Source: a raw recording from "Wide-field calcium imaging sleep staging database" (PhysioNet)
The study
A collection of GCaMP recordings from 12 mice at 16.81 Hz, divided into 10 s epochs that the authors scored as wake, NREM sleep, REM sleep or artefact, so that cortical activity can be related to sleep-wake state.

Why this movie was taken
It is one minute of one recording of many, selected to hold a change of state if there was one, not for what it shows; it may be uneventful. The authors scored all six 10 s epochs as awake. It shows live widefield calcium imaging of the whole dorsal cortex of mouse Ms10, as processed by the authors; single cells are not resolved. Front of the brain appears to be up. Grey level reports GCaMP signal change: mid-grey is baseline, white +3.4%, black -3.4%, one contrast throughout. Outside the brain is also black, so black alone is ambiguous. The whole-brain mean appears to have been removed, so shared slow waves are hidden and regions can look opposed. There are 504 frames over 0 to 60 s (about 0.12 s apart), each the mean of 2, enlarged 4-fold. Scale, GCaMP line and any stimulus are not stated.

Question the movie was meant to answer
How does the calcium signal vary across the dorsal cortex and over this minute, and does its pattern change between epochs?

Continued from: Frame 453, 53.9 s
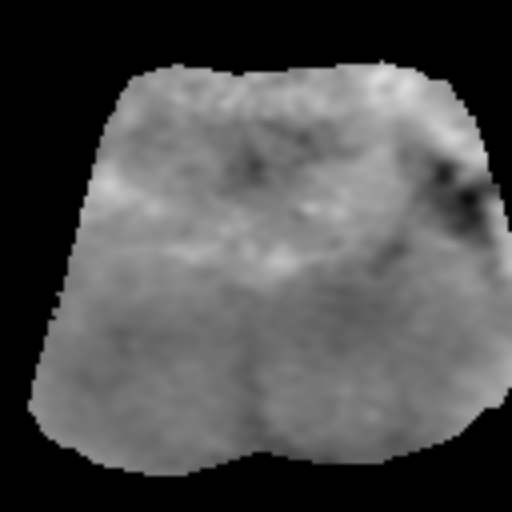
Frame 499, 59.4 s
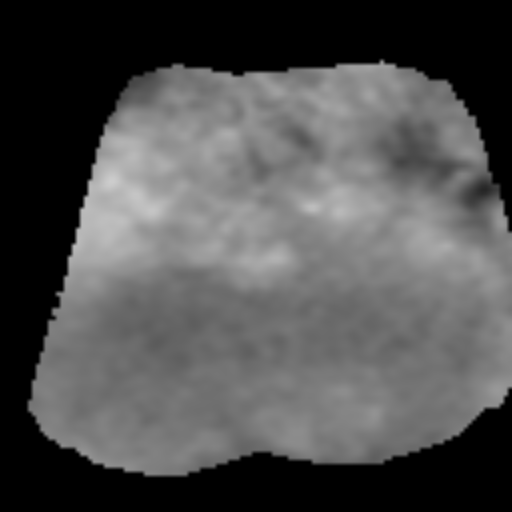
Sensorimotor cortex fires a short pulse, stays modestly active near the midline, then recruits lateral cortex opposite the wedge in a new, broader burst. At 54.0 s both lateral arms and the band's rear border brighten as the wedge turns black, and the wedge side stays brighter through 54.8 s. The medial band then persists at a lower level, keeping its curved rear border. By 59.4 s face or whisker territory opposite brightens strongly, with a weaker patch on the wedge side, while parietal cortex dims bilaterally. This again fits movement drive with rapid inhibition or mean removal.

The wedge remains black until about 54.9 s, then a bright far-lateral patch replaces it, visible at 55.7 s, strongest near 56.5 s and faded by 58.4 s. It lies entirely on the wedge's footprint and again follows a wedge, which makes a filtering rebound plausible, though mouth or face firing could contribute. Dark wedge-side patches return at 59.4 s, so the mouse is probably moving again.

Medial engagement has been nearly continuous from about 36 s except for a lapse from 50.3 to 52 s, and no abrupt switch follows an epoch boundary. This suits varied waking behaviour, although mean removal could hide shared slow waves.

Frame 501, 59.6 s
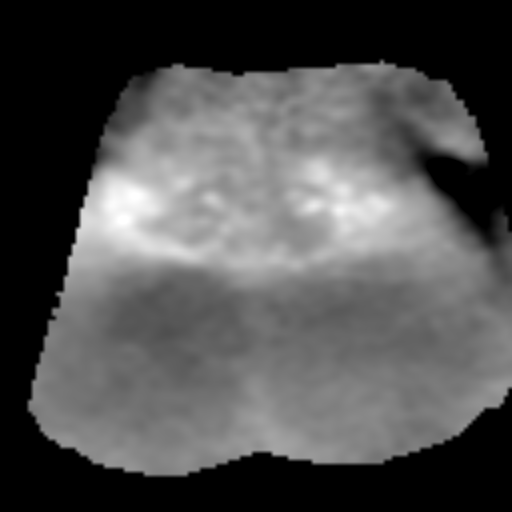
The bilateral sensorimotor burst intensifies within about a quarter of a second, fast enough for synchronous firing and calcium entry but too fast for a typical blood response. Face or whisker territory opposite the wedge nears the top of the range, while a patchy focus on the wedge side catches up closer to the midline. By 59.6 s a thin active arc joins the hemispheres along the rear border of the band, around less active patches. These could separate limb and trunk maps, but their fine pattern has looked the same at earlier peaks, so vessels or uneven GCaMP expression may shape it. A shared movement drive with sensory feedback is likely, again recruiting the two sides unequally.

Parietal cortex dims further in step, more opposite the wedge, which fits rapid inhibition with some contribution from mean removal. The posterior end of the retrosplenial midline brightens at the same time, but it does so as the wedge spreads, so movement could produce that contrast.

The wedge turns black by 59.5 s and then broadens, suggesting movement or obstruction. The burst was already rising at 59.4 s, so the full wedge did not start it. The cortex is highly engaged, consistent with the wake score.

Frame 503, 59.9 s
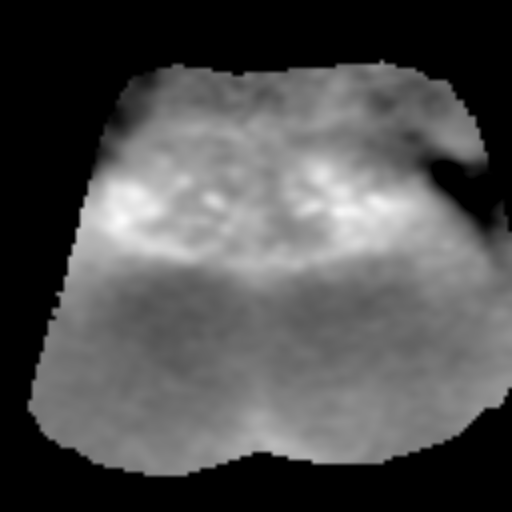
The bilateral sensorimotor burst reaches a plateau and evens out between the hemispheres. Face or whisker territory opposite the wedge is highest at 59.6 to 59.8 s and softens by about a tenth at 59.9 s, while the wedge-side focus climbs until 59.8 s and then levels off, its lateral part still rising slightly toward the wedge. Such a lag of a tenth of a second or two suits a shared movement drive recruiting the hemispheres slightly out of step, perhaps with callosal input helping the later side; GCaMP kinetics and two-frame averaging blur the exact delay.

Parietal cortex stays dim on both sides, more opposite the wedge, and changes by less than 0.1% even as the wedge-side sensorimotor cortex catches up. The dimming therefore does not follow each local change closely, and inhibition and mean removal both remain possible.

The wedge shrinks only slightly, while the opposite frontal edge darkens further, probably through movement or obstruction. The burst is still in progress as the record ends, so most of its decay, and any delayed blood response, go unseen.

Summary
When cortical neurons fire, calcium enters them and GCaMP brightens, so each point pools many cells. Over this minute, local bursts recur in sensorimotor cortex, usually bilateral but unequal and often lasting about a second. An anterolateral burst ends by 1 s, then a frontal burst, mainly one-sided, peaks near 2.2 s. Short sensorimotor bursts follow at 7.4, 11.3 (before an intense frontal burst at 12 s) and 21.6 s, with a quiet spell from about 9 to 10.5 s. From 27 s the bursts form a band across the midline, probably limb and trunk cortex, with lateral face or whisker territory joining at times (32, 38.9, 43.7, 49.2, 54 and 59.6 s). The medial band stays raised without a break from about 36 to 50 s, lapses until 52 s and then resumes at a lower level. Parietal cortex often dims with a burst and often rises about a second after one. Whisking, licking or limb movement probably drives these bursts through motor commands and sensory feedback, as facial movement does in other mice [PMC9653484], but no behaviour was recorded. A deep lateral wedge that comes and goes within tenths of a second is probably movement or obstruction. Its onsets coincide with sensorimotor rises more often than chance, which fits movement behind both. Bright flares on its footprint cannot be trusted as firing: the same patch turns both black and bright in another awake recording of this mouse.

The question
The movie answers this partly. Signal variation is clear: sensorimotor and frontal cortex fluctuate most, while posterior cortex changes more weakly. The pattern turns over within seconds, from lateral (0.0 s) to a frontal focus (14.1 s), a bilateral band with frontal dimming (32.4 s), a medial band (47.5 s) and a strong bilateral burst with parietal dimming (59.9 s). Between epochs, the medial band averages about 0.3, 0.2, 0.5, 0.7, 0.8 and 0.5%, so engagement builds to the fifth epoch and then falls back, but nothing switches abruptly at an epoch boundary; the fade across 50 s resembles other burst endings. This fits six wake scores but cannot confirm them: mean removal could hide shared slow waves, and there is no EEG, muscle or behavioural record here.

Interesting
1. Parietal cortex dims in about six of ten clear sensorimotor bursts, and swings above baseline about a second after several (1.0, 8.5, 33.9, 39.6 s). It barely dims at the strong peaks of 27.0, 43.7 and 49.2 s, and at 38 to 39 s it follows the lateral arms rather than the medial band. This could be local inhibition during movement followed by release. Confidence is low to moderate for the pairing, low for the cause, because mean removal alone favours opposition. Reanalyse without mean removal, with haemoglobin correction, then image or silence parietal interneurons.

2. Bursts often start in one hemisphere and the other catches up (37.7 s, 59.6 to 59.9 s), with the leader varying; over the whole minute the two medial sides rise and fall together with no average lead. Shared drive plus callosal input could explain this, or unequal limb or whisker movement. Confidence is moderate for the asymmetry, low for the mechanism. Film both sides of the body and silence callosal axons.

3. Small bright spots and rings recur in the same medial places (37.7, 47.5, 59.9 s), also appear in two other recordings of this mouse, and invert when the band is low. A fixed pattern of vessels or GCaMP expression scaling a broader signal fits this well; body-part maps remain possible. Confidence is high for recurrence, low to moderate for meaning. Map responses to touch on each limb, then compare with vessel and raw fluorescence images.

